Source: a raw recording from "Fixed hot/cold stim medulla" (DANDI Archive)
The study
The authors image live larval zebrafish by two-photon microscopy while the water flowing past is warmed and cooled, to study how medulla neurons represent hot and cold. Optical planes are recorded one after another, each during its own run of the temperature sequence.

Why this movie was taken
It is one plane (index 12) of many from fish 92 (5 days old, nac -/-; Elavl3-H2B:GCaMP6s), aimed at the medulla (hindbrain); neighbouring regions may be included. It was not chosen for its content and may be uneventful. The indicator sits in neuronal nuclei; each small spot is a nucleus, brighter when its neuron is active. One grey panel, 0-1068 s, 171 frames, each a 6.3 s average, so faster changes are blurred; 0.893 µm per pixel. Smoothed, fixed contrast, no motion or bleaching correction; fine speckle is photon noise, and focus can drift. Approximate water temperature: 24.6 °C at 0 s, 18.6 by 77 s, 24.8 by 105 s, 23.5 by 137 s, 29.9 by 165 s, 27.7 by 194 s, 32.7 by 221 s, 31.6 by 307 s, 18.0 by 415 s, held to 497 s, 24.7 by 542 s, held to 625 s, 31.5 by 660 s, 31.9 by 730 s, 25.2 by 809 s, held to 866 s, 18.0 by 925 s, held to 970 s, 28.1 by 1005 s, 24.6 by 1050 s, 29.1 at the end.

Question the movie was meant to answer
Does the fluorescence of nuclei in this plane change with water temperature, and if so, where and when?

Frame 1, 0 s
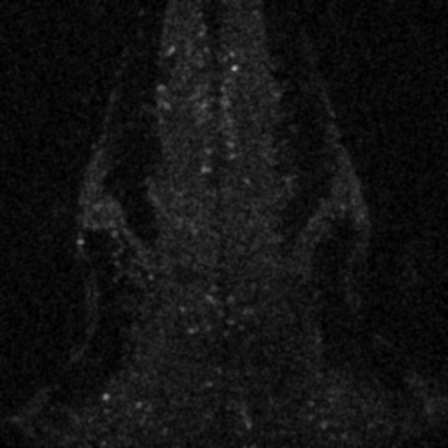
We are looking through the hindbrain of a 5-day-old larval zebrafish, where thermal input is turned into commands for swimming and turning. In larval zebrafish, trigeminal sensory neurons detect skin temperature and send axons into the hindbrain; earlier work on heating found hindbrain neurons that follow temperature level or its rate of change, some excited and others suppressed. Here H2B holds GCaMP6s in neuronal nuclei, so each spot reports nuclear calcium, a slow, smoothed trace of recent firing. The coming cooling and warming cycles ask which nuclei prefer cold, heat or change itself, and whether they adapt during holds.

At 24.6 °C, before the first cooling, most neurons are dim, merging into a faint haze across the brain. Brighter nuclei lie in loose rows on both sides of the midline in the narrow part, probably the medulla tapering toward the spinal cord, with a few at its lateral edge and a scattered group near the midline in the broader part. The dark spaces flanking the brain are probably the ears, with dim tissue around them that may include cranial ganglia. The bright nuclei may be tonically active or simply rich in indicator; one frame cannot separate these, so this is the baseline for comparison.

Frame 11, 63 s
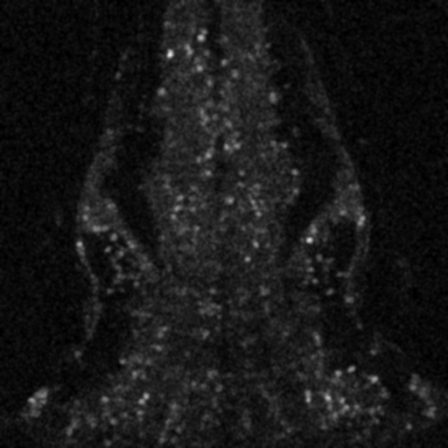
Neurons across this plane are being recruited as the water cools toward 18.6 °C, fitting a cold-driven response, although a single cooling cannot prove it. Medial nuclei in the narrow medulla brighten first, by 13–19 s, but the water has then cooled by only about half a degree and the focus is still settling, so this first rise is weak evidence for cold. From about 31–44 s (below roughly 23.6 °C) more join on both sides: in the mid-hindbrain, in the pockets flanking the brain and most steeply in the far lateral clusters and lateral broad part, whose signal rises about fourfold by 63 s against less than twofold in the medulla. The lateral nuclei are still rising at 63 s, suggesting they follow falling temperature, with slow nuclear calcium adding delay. Not all do: two lateral nuclei on one side peak at 13–19 s and fade, and one at the brain's margin flares at 44–50 s, so these are transient or spontaneous.

The haze changes far less than the selected nuclei, arguing against a purely optical effect of cooling. The bright-nucleus pattern changed before 13 s, probably with focus, and afterwards the tissue slides only about 2 µm along the body axis. The pockets in the broader part contain neurons, so they are not simply empty ear spaces as I suggested.

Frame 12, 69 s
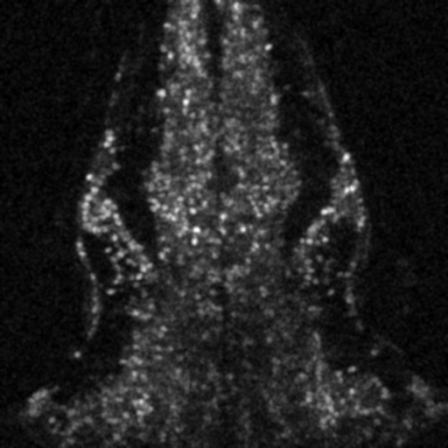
A surge of cold-driven activity and a shift of the brain through the focal plane probably coincide here, so the sudden crowd of nuclei is part recruitment and part new cells coming into view. Within one 6.3 s frame, as the water cools through about 19.5 °C, tightly packed nuclei appear through the medulla and the flanking tissue and the haze rises by about 70%. Nuclei in the pockets largely keep their places yet become roughly one and a half to two times brighter, which is best explained by real firing there.

The medulla is less readable. A dark gap that may be ventricle opens on its midline, and many of the bright medial nuclei vanish; nuclear calcium usually decays too slowly for such a clean exchange, and activity cannot open a midline space. The displacement is small, about 2 µm along the body axis plus an unknown change of depth or tilt. The fish may have struggled, perhaps because of the cold, but no movement is visible here. Individual medullary responses need a fresh baseline from here.

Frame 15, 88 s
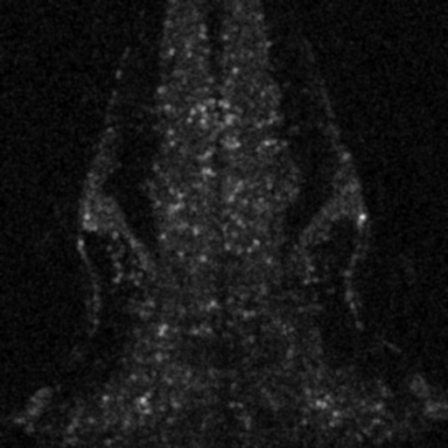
Many neurons are probably falling quiet together as the water passes its coldest point near 77 s and starts to warm. Nuclei in the pockets flanking the brain are brightest at 75 s, begin fading by 82 s and are mostly dim by 88 s, although the outlines of these pockets barely move. A decline over 10–20 s fits nuclear GCaMP6s calcium clearing after firing drops. It could mark the end of a cold drive or the decay of a burst linked to a struggle; one cycle cannot separate them.

The focal plane is also shifting, probably back toward its earlier level. The ventricle-like gap closes by 75 s, and an arc of medial nuclei emerges by 82 s and outlasts the general fading. The haze dims too, so focus may contribute to the loss. The narrow medulla's midline cleft persists, so the return may be incomplete and its individual nuclei remain hard to compare.

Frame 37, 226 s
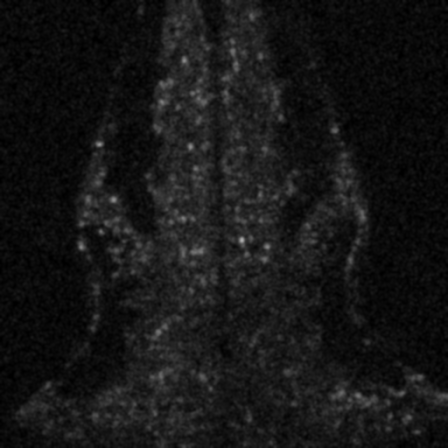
Neurons beside the midline of the narrow medulla become the most active group here, then fall quiet as the water warms, which fits a cool-preferring or warmth-suppressed set. The crowd seen at 88 s is gone by 113 s. Paired medial rows then brighten up to 132 s, around a slight cooling to 23.5 °C, along with one intense midline nucleus farther along the hindbrain. Most are dim by 157 s, during warming towards 29.9 °C, while the general haze falls much less. A few medial nuclei remain at 182–201 s, but weakly, although the brain's outline at 201 s closely matches that at 113 s. This favours lower activity over focus loss, but spontaneous firing could also explain it.

As the water passes about 31 °C, nuclei appear in a single step at 214 s along the medulla's edges, in the pockets and across the mid-hindbrain, more than doubling their signal in the medulla and mid-hindbrain by 226 s. Heat may recruit them, but the pockets change shape and the midline cleft lengthens in the same frame, so the plane has shifted again. Such shifts near both temperature extremes could reflect struggling or thermal drift.

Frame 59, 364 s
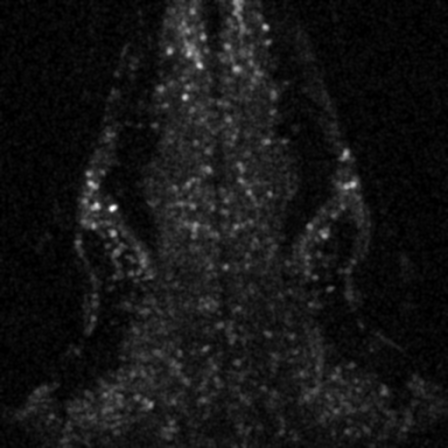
Neurons are being recruited by the cooling itself, probably before the water is cold. Through the hold near 32 °C, the nuclei along the medulla's edges stay raised with little decline until about 283 s, and roughly half of their rise still remains at 308 s; the mid-hindbrain nuclei fluctuate and lose more. Most of the loss falls between 283 and 295 s, together with a change in the outlines, so depth drift explains it at least as well as adaptation. This fits a largely sustained heat response. Cooling begins at about 307 s, and little changes by 320 s. By 339 s, at roughly 27–28 °C, medial nuclei in the narrow medulla brighten on both sides. By 364 s they are intense, joined by the mid-hindbrain, the flanking pockets and lateral clusters that may be cranial ganglia.

The medulla therefore leads the other regions by a few frames. The water is now only near the starting 24.6 °C, so these neurons probably respond to falling temperature or to release from heat suppression, rather than to absolute cold.

The midline cleft shortens between 320 and 339 s, so the plane shifted again. Outlines change less from 339 to 364 s, when most of the brightening occurs, favouring real activity.

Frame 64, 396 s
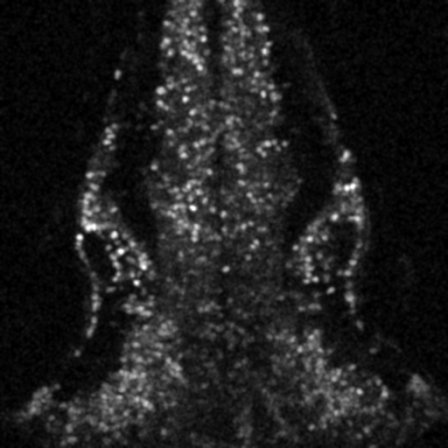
Cooling is now recruiting a second, much larger set of neurons as the water falls from roughly 24 to 20 °C. The medial nuclei of the narrow medulla, already intense at 364 s, change less, whereas nuclei along its edges, across the mid-hindbrain, in the pockets and in the lateral clusters rise frame by frame, fastest from 383 s. This staggering suggests different cold thresholds, or circuits that accumulate the cooling signal, with nuclear calcium adding lag.

The response is selective: neurons near the midline of the broad part do not join, and one bright nucleus beside a pocket fades, so it was transient, suppressed or lost from focus. That selectivity argues against cooling simply brightening GCaMP. Most outlines hold, but new streaks near the broad midline suggest a slow focus drift that may exaggerate the contrast.

Many of the same nuclei are bright as at 69–75 s in the first cooling, which supports a reproducible cold-recruited set.

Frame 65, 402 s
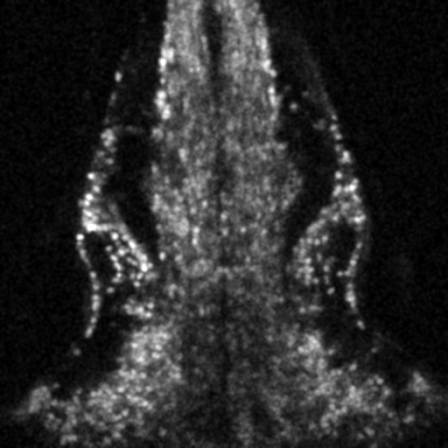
The brain has probably shifted through the focal plane, perhaps during a struggle, so the loss of separate bright nuclei is not evidence that the cold-recruited neurons fell silent. Within one 6.3 s frame, with the water near 20 °C and still cooling, almost all the separate nuclei across the medulla and mid-hindbrain give way to lengthwise-streaked haze about twice as bright. Nuclear GCaMP6s clears too slowly for this, and silence would not brighten the haze. The streaks could be nuclei smeared by movement during averaging, or a deeper or shallower layer of packed nuclei and fibres.

The medulla's midline cleft sharpens and extends, nuclei line its edges, and a thin strand now spans one flanking space, all favouring a new depth. Nuclei in the pockets and lateral clusters move only about 1 µm, stay resolved and brighten by roughly a quarter to a third or more, so the displacement is uneven and cold-driven firing is still rising there.

A similar jump came near 19–20 °C in the first cooling. In both, a real surge in nuclei that hold their places accompanies the displacement, suggesting that a shared burst, cold-triggered movement or thermal displacement goes with this temperature.

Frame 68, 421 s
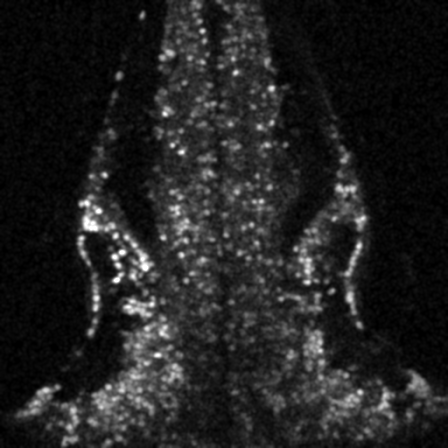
The cold response peaks at about 408 s, just before the water reaches 18 °C, and is already starting to fade by 421 s. Pocket and lateral nuclei that hold their places brighten again from 402 to 408 s, so the surge is partly real. Across the medulla and mid-hindbrain the brain is also settling at a new depth: packed nuclei replace the streaked haze by 408 s, the strand across the flanking space fades, and from 415 s individual nuclei keep their places. Some of these nuclei are therefore coming into view rather than newly firing. The stepwise change favours a real depth change over motion smear at 402 s, though the cause remains unseen.

Between 415 and 421 s, many nuclei dim modestly while the water stays cold, probably as calcium clears after a burst tied to cooling or struggling. The pockets and lateral clusters remain the brightest, but they dim by a similar fraction to the medulla, so there is no sign yet that they hold their response better. Because the fading begins without rewarming, the fading at 88 s need not have marked the end of cold drive. Residual drift could contribute, so the rest of this hold is the better test of adaptation.

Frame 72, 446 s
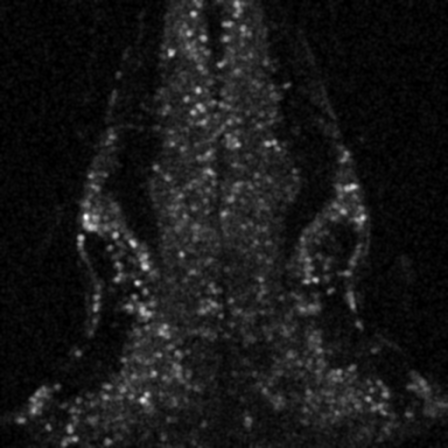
Most cold-recruited neurons are falling quiet although the water stays at 18 °C, which fits adaptation, or a response to cooling that ends once the temperature stops falling. Nuclei in the mid-hindbrain, the pockets and the lateral clusters dim progressively from 421 to 446 s, to about half or less of their brightness, many while keeping their places. The fading over tens of seconds suits calcium clearing from nuclei as firing drops. The pockets and lateral clusters therefore do not hold a sustained cold response as groups; only a minority, such as nuclei at the pockets' outer corners and inner edges, stay clearly bright.

The decline is not uniform. Scattered nuclei beside the midline of the narrow medulla remain bright or emerge, and a few isolated ones brighten near the pocket and in the broad part, perhaps neurons with persistent or delayed cold activity.

Slow depth drift probably exaggerates the loss and may reveal some of these cells: the medullary cleft lengthens, and the strand across the flanking space returns by 440–446 s.

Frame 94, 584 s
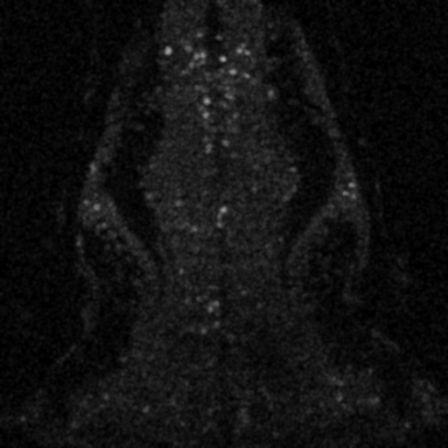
Warming is ending a sustained cold response in the medulla. The pockets and lateral clusters keep fading during the 18 °C hold, but many nuclei in the narrow medulla, with some in the adjoining mid-hindbrain, stay bright and strengthen between about 465 and 490 s. Some neurons therefore adapt, while others probably follow cold level. Warming starts near 497 s, and by 515 s, at only about 20–21 °C, most of the persistent set have dimmed by about half, fitting loss of cold drive or active suppression by warming.

Three nuclei in one flanking pocket outlast the rest: they are intense at 515 s, two persist at 540 s, and all are faint by 559 s, suggesting slower calcium clearance or prolonged firing.

At 24.7 °C, medial medullary nuclei are active by 547 s and remain so through 584 s, and a midline mid-hindbrain pair flickers from 547 s. These are largely the same nuclei that were bright at 113–132 s, again near 24 °C, suggesting a set active at intermediate temperature. The flanking tissue changes shape between 515 and 559 s, so a focal shift may add to the losses and help reveal this set, though the haze falls far less than the nuclei.

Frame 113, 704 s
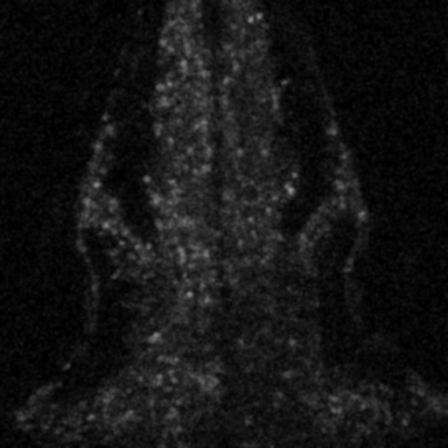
The medial medullary neurons stay active through the hold near 24.7 °C and fall quiet as the water warms. Their rows change membership between 584 and 603 s, probably with a small drift in depth, but the signal holds until about 628 s. It then drops by roughly two thirds by 647 s, as the water passes from about 25.5 to 29 °C. This fits tonic activity at intermediate temperature that warmth suppresses, and argues against a transient response to the earlier warming that adapts.

From about 30 °C, at 653–666 s, nuclei appear across the medulla, the mid-hindbrain, the pockets and the lateral broad part. Those in the medulla and mid-hindbrain lose most of their rise by 672 s and return at 704 s, whereas the pockets stay nearly level. The temperature is almost steady, so neurons simply tracking heat level should not pulse this way. Repeated bursts, perhaps tied to struggling against heat, could explain it. But a strip of tissue at the medulla's edge and the shape of the flanking spaces come and go with the nuclei, and the medulla slides by about 3 µm, so the plane is probably moving too. The stronger crowd on one side at 704 s could be tilt or lateralised activity.

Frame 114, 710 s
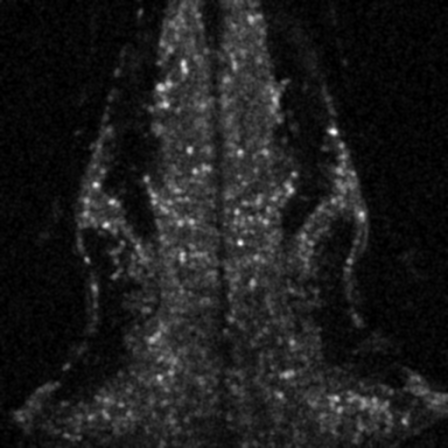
Nothing here shows the neurons entering a new state; the light collected from the whole tissue jumps instead. Within one 6.3 s frame, at a nearly steady temperature near 31.4 °C, the haze brightens about 1.7-fold in the medulla, mid-hindbrain and lateral parts alike, and even near the broad midline, where neurons have responded little to any stimulus. Most nuclei stay exactly where they were, so a change of depth is a poor explanation. A change in illumination or in the optical path is most likely, though its cause is unseen, and brightness before and after this moment should not be compared directly.

Some activity probably continues underneath. Paired medial nuclei, a cluster at the mid-hindbrain's edge and several nuclei along the pockets and outer head margin keep their places and gain somewhat more than the haze, and one near the midline now stands out strongly. The one-sided crowd of 704 s evens out, which makes lateralised activity less likely than a brief tilt or movement during that frame. A shared burst, perhaps after a struggle, could add to the step; calcium from a burst should decay over tens of seconds, whereas an optical change would not.

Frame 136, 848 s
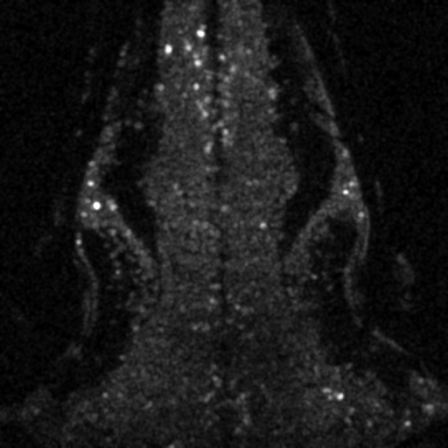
Neurons in this plane probably respond to cooling itself, because they are recruited above 25 °C and most fall quiet once the temperature levels off. The crowd seen at 710 s largely persists at 735 s, slightly weaker in the medulla and mid-hindbrain and unchanged in the pockets. The haze has not decayed as calcium would: it stays close to its raised level, and at 848 s is still nearly twice that at 584 s, at a similar temperature, so the step at 710 s was probably mostly optical.

As cooling proceeds, medial medullary nuclei strengthen from about 754 to 779 s (roughly 30 to 28 °C). They and the mid-hindbrain, pocket and lateral nuclei peak near 792–804 s, at about 26–27 °C. During the hold at 25.2 °C, most dim by 823 s and are faint by 848 s, while the haze falls much less, fitting calcium clearance after the cooling drive ends.

A few medial medullary and pocket nuclei stay bright, perhaps adapting more slowly. The medial rows closely match those of the earlier hold near 24.8 °C, which was reached by warming rather than cooling, so tonic activity near 25 °C is the simpler explanation for them.

The midline cleft and lateral outlines change between 754 and 779 s, so a depth shift may contribute to the early recruitment; they change less during the later fading.

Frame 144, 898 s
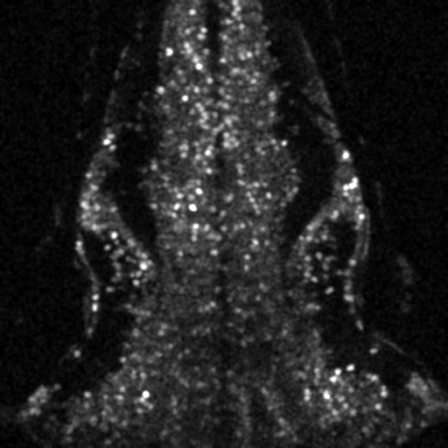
Cooling is recruiting neurons again, this time from a quiet baseline, which is good evidence for a genuine cold-driven response. Late in the 25.2 °C hold, a few nuclei in one flanking pocket stay intense through 854 s but fade by 867 s, so their activity was transient, while several medial medullary nuclei persist, fitting tonic firing.

Once cooling starts near 866 s, medial medullary nuclei and a lateral cluster in the broad part strengthen by 873–880 s (roughly 24 °C). Mid-hindbrain and pocket nuclei follow, clearly by 892 s. At 898 s, near 21 °C, many more join on both sides, along with nuclei in the lateral margins.

The midline cleft and pocket outlines largely hold, so a plane shift is unlikely to explain most of this. The abrupt last step under smooth cooling suggests a threshold or a shared burst, perhaps linked to struggling, layered on the graded response.

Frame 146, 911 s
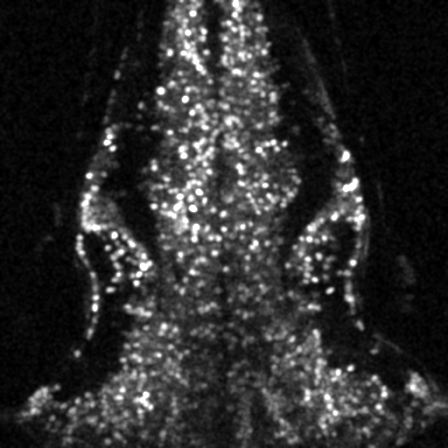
Cooling is driving widespread recruitment of hindbrain neurons, and here the evidence for real activity is strong because many nuclei brighten where they stood. The rise is modest at 905 s and much larger by 911 s, when the water is near 20 °C and still cooling. Nuclei across the narrow medulla and mid-hindbrain, in both pockets and along the head margins intensify together, and the lateral broad part joins on both sides. Its midline stays comparatively dim, so the response remains selective.

The late, broad increase probably combines accumulating cold drive with a shared excitatory or motor-related burst, smoothed by slow nuclear calcium. Cold could also slow calcium clearance and enlarge the signal.

The cleft and pocket outlines hold, although sharper nuclei and small changes in the flanking tissue leave room for a slight focus shift. The step I noted at 898 s was therefore an early stage of recruitment, and similar surges near 19–20 °C in earlier coolings probably contained real activity beneath the movement.

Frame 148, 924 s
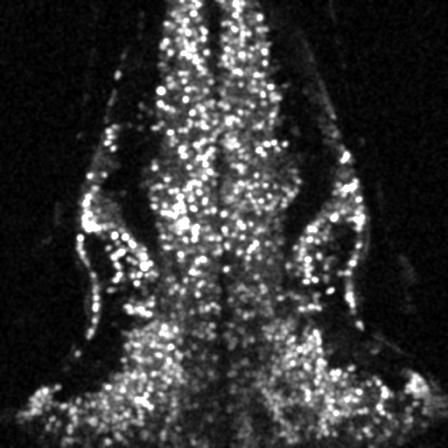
Cold-driven recruitment is still building as the water nears 18 °C, and it grows on all fronts together. From 911 to 924 s, nuclei in the lateral broad part, the mid-hindbrain and the pockets on both sides brighten by roughly a third to a half, with the bands just beyond the pockets and many nuclei in the narrow medulla. The medulla and pockets appear to change less partly because about half of their nuclei have now reached the top of the display range. Neurons near the broad midline remain much dimmer, so the selectivity seen earlier holds. Nuclei that stay within range in every region pass half of their rise at about 905–911 s, so there is no clear spread from one region to the next; a shared drive that accumulates with cooling fits better than separate regional thresholds, although slow nuclear calcium could hide short delays.

Most bright nuclei keep their places, favouring real activity. However, the dark midline gap in the mid-hindbrain narrows to a thin line by 924 s and tissue beside one pocket dims, so a small depth shift or tilt may exaggerate the last step. The coming hold will test whether these neurons adapt.

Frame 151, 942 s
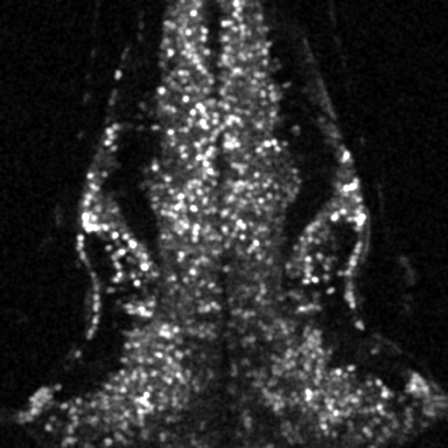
Most cold-recruited neurons are now reducing their firing although the water stays near 18 °C, repeating the adaptation seen in the previous cold hold. The fading starts slightly at 930 s, just after cooling stops, and deepens at 936 and 942 s. It affects nuclei across the narrow medulla and mid-hindbrain, the pockets, and the lateral broad part on both sides, so no region as a whole holds its response. A drive that follows falling temperature, or a burst that ends near the coldest point, would explain this, with nuclear calcium clearing over tens of seconds.

Many nuclei dim exactly where they stood, including an isolated midline one in the mid-hindbrain, and the outlines largely hold, so activity loss is the better explanation. A curved row near the midline becomes clearer, however, suggesting slight drift.

Several pocket nuclei, marginal nuclei and scattered medial medullary ones stay bright: they may adapt more slowly or follow cold level, which the rest of the hold can test.

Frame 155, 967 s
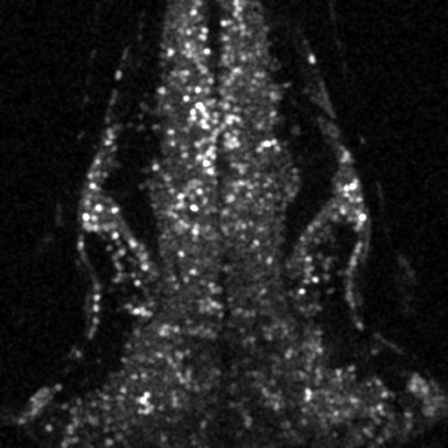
Cold-recruited neurons keep adapting while the water stays near 18 °C, leaving a smaller set with sustained activity. Nuclei in the mid-hindbrain and on both sides of the broad part dim steadily from 942 to 967 s, many in place and with little change in brain outline. This favours calcium clearing after firing drops, although slight drift could still add to the loss. Many pocket and marginal nuclei now fade too, so most of those I flagged as persistent were probably just slower to adapt.

The clearest survivors are medial nuclei in the narrow medulla, especially a cluster around the midline where it widens, with a few at the pockets' outer corners and two compact groups in the lateral broad part. A persistent medullary set also appeared in the previous cold hold, supporting neurons that follow cold level; tonic firing remains possible until rewarming tests it.

Isolated nuclei at one pocket's inner end and along the head margin flare by 967 s, probably spontaneous or delayed activity.

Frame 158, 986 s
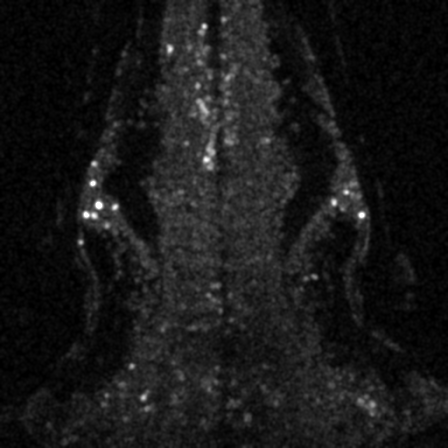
Warming is silencing most of the remaining cold-active neurons, including the persistent medullary set, which supports neurons driven by cold level or suppressed by warming, rather than simple tonic firing. Little changes by 974 s, just after warming starts. By 980 s, with the water only near 19 °C, the medullary nuclei have lost nearly half of their brightness, and nuclei in the mid-hindbrain and lateral broad part have dimmed with them; by 986 s (roughly 21–22 °C) most have merged into the haze. Such a large loss after about one degree suggests that the direction of change matters as well as the level. It is faster than the adaptation during the hold, and repeats the loss at the previous rewarming. Warmer tissue may also speed calcium clearance and dim GCaMP slightly.

The medial cluster at the midline fades last, leaving a few nuclei beside the cleft that may be tonic or slow to clear. Nuclei at the pockets' outer corners behave differently: several stay intense, and a few brighten by 986 s, possibly a warming response or spontaneous firing.

The tissue has moved by only about 1 µm at 980 s, when the dimming is already large, so focus loss is unlikely to explain it. By 986 s the medulla has slid about 3 µm, so the fate of individual nuclei is less certain.

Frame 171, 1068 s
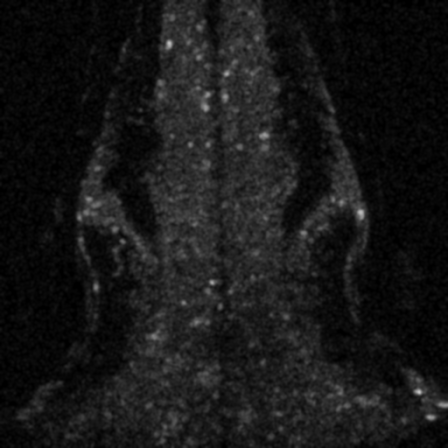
Medial neurons of the narrow medulla become prominent again as the water passes through the mid-twenties, then fade with rewarming, which fits the set active at intermediate temperature better than a response to falling temperature alone. As the water warms to 26 °C by 999 s, and on to 28 °C, the midline cluster and most of the pocket-corner nuclei are gone or faint, so the corner brightening at 986 s was mostly transient rather than a sustained warming response, though two corner nuclei on one side last to about 1005 s. Scattered lateral nuclei in the broad part flare at 999–1011 s, perhaps to warming, spontaneously or because the plane has moved.

During the brief cooling toward 24.6 °C, medial and nearby medullary nuclei brighten on both sides from 1024 s and are near their full level by 1030 s, holding it to about 1049 s, with only isolated mid-hindbrain and pocket cells joining. They are largely the nuclei that were bright at 113–132 s and throughout 547–584 s, the latter in a steady hold near 24.7 °C, so cooling is not required for their activity. The wider crowd does not appear, fitting its need for deeper or longer cooling. Most are dimmer by 1062 s and weak by 1068 s, near 29 °C, while a group at one far lateral margin appears.

The brain slides several micrometres while warming, back during the brief cooling and away again by 1068 s, and the tissue spanning the flanking space changes with it. These cells therefore come and go together with both temperature and depth, and this movie cannot fully separate the two.

